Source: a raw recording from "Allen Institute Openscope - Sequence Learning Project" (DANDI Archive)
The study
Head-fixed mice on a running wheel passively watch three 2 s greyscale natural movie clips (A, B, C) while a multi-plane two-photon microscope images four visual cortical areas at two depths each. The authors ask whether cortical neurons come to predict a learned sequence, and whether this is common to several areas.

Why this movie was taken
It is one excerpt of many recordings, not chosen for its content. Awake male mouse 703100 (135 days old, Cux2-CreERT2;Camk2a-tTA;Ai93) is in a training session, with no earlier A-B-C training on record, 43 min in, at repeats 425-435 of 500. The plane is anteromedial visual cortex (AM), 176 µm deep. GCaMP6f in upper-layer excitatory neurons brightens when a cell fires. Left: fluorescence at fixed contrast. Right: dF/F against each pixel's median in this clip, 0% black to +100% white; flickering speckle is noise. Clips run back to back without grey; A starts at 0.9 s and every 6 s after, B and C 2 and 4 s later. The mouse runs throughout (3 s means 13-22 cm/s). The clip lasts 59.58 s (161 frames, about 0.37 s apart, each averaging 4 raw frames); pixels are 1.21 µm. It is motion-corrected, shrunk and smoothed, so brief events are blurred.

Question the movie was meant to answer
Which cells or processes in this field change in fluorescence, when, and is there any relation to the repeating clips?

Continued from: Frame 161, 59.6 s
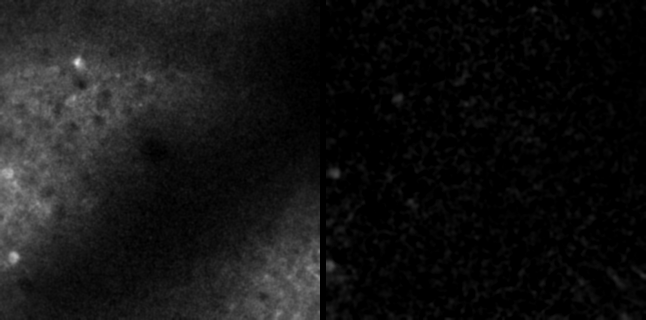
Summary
Upper-layer excitatory neurons in AM fire sparsely. Spikes admit calcium, GCaMP6f brightens, and the signal fades as calcium clears. Strong bursts also lit dendrites, probably because spikes invaded them, and thin processes faded before somata. The edge neuron was bursting at 0.0 s, and again at 10.8, 19.4, 22.7, 49.9 and 54.7 s, with somatic decays of up to several seconds. Its branched neighbour began bursts near 6.7, 10.1, 12.7, 18.2, 23.1, 30.9, 42.5 and 54.7 s.

Activity followed an order. A late-C cell fired as C gave way to A (8 of 10 cycles). The upper neuropil cell (7 of 10) and dimmer cell (8 of 10) rose near A's onset. A ring neuron followed 0.7-1.0 s into all ten As, with a cell beside the steadily bright neuron (9 of 10), and late A was often quiet. The dimmer cell fired again 0.4-1.0 s into B (7 of 10), and the C neuron about 1 s into C (7 of 10).

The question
Largely answered for this clip. Individual somata, and dendrites during strong bursts, changed against mostly quiet neuropil. Of 81 active sites, 22 were tied to clip phase at p<0.01 when trials were shuffled, where about one is expected. The edge neuron was not: it burst near C's onset at 10.8 and 22.7 s but was silent at 28.7, 35.0 and 41.0 s. Running is an unlikely cause of the locking, since its 3 s means show no 6 s rhythm (17.6 against 17.9 cm/s in alternate bins), though faster changes are unseen. In a random-order recording of the same field two days earlier, with no A-B-C training on record, cells at matching positions kept similar phases: one near the top fired about 0.7 s into all five As, the dimmer cell answered A and B, and the C neuron fired about 1 s into most Cs. Much of the locking therefore probably reflects clip content. This excerpt alone cannot test prediction or learning.

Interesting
1. The late-C cell fires before A, which could look like anticipation. In the random-order recording it also fired late in C when B or another C followed, so C's closing images probably drive it. Moderate confidence. Test whether its size or lead grows over the 500 repeats.

2. Six of the branched neuron's eight bursts began between 1.3 s into C and A's first images, though several cycles had none. The cell also burst during grey screen in the random-order recording, so the clip change may only gate internally driven bursting. Low confidence. Test against shuffled cycles over all repeats.

3. The edge soma stayed bright for seconds after its dendrites faded, partly because the display saturates. Below saturation it decayed with a time constant near 0.9-1.0 s after big bursts and 0.6-0.7 s after small ones, against 0.4-0.5 s in two other cells. Calcium load, continued spiking or sensor buffering could explain this. Moderate confidence. Test with cell-attached recording and faster imaging of soma and dendrite.

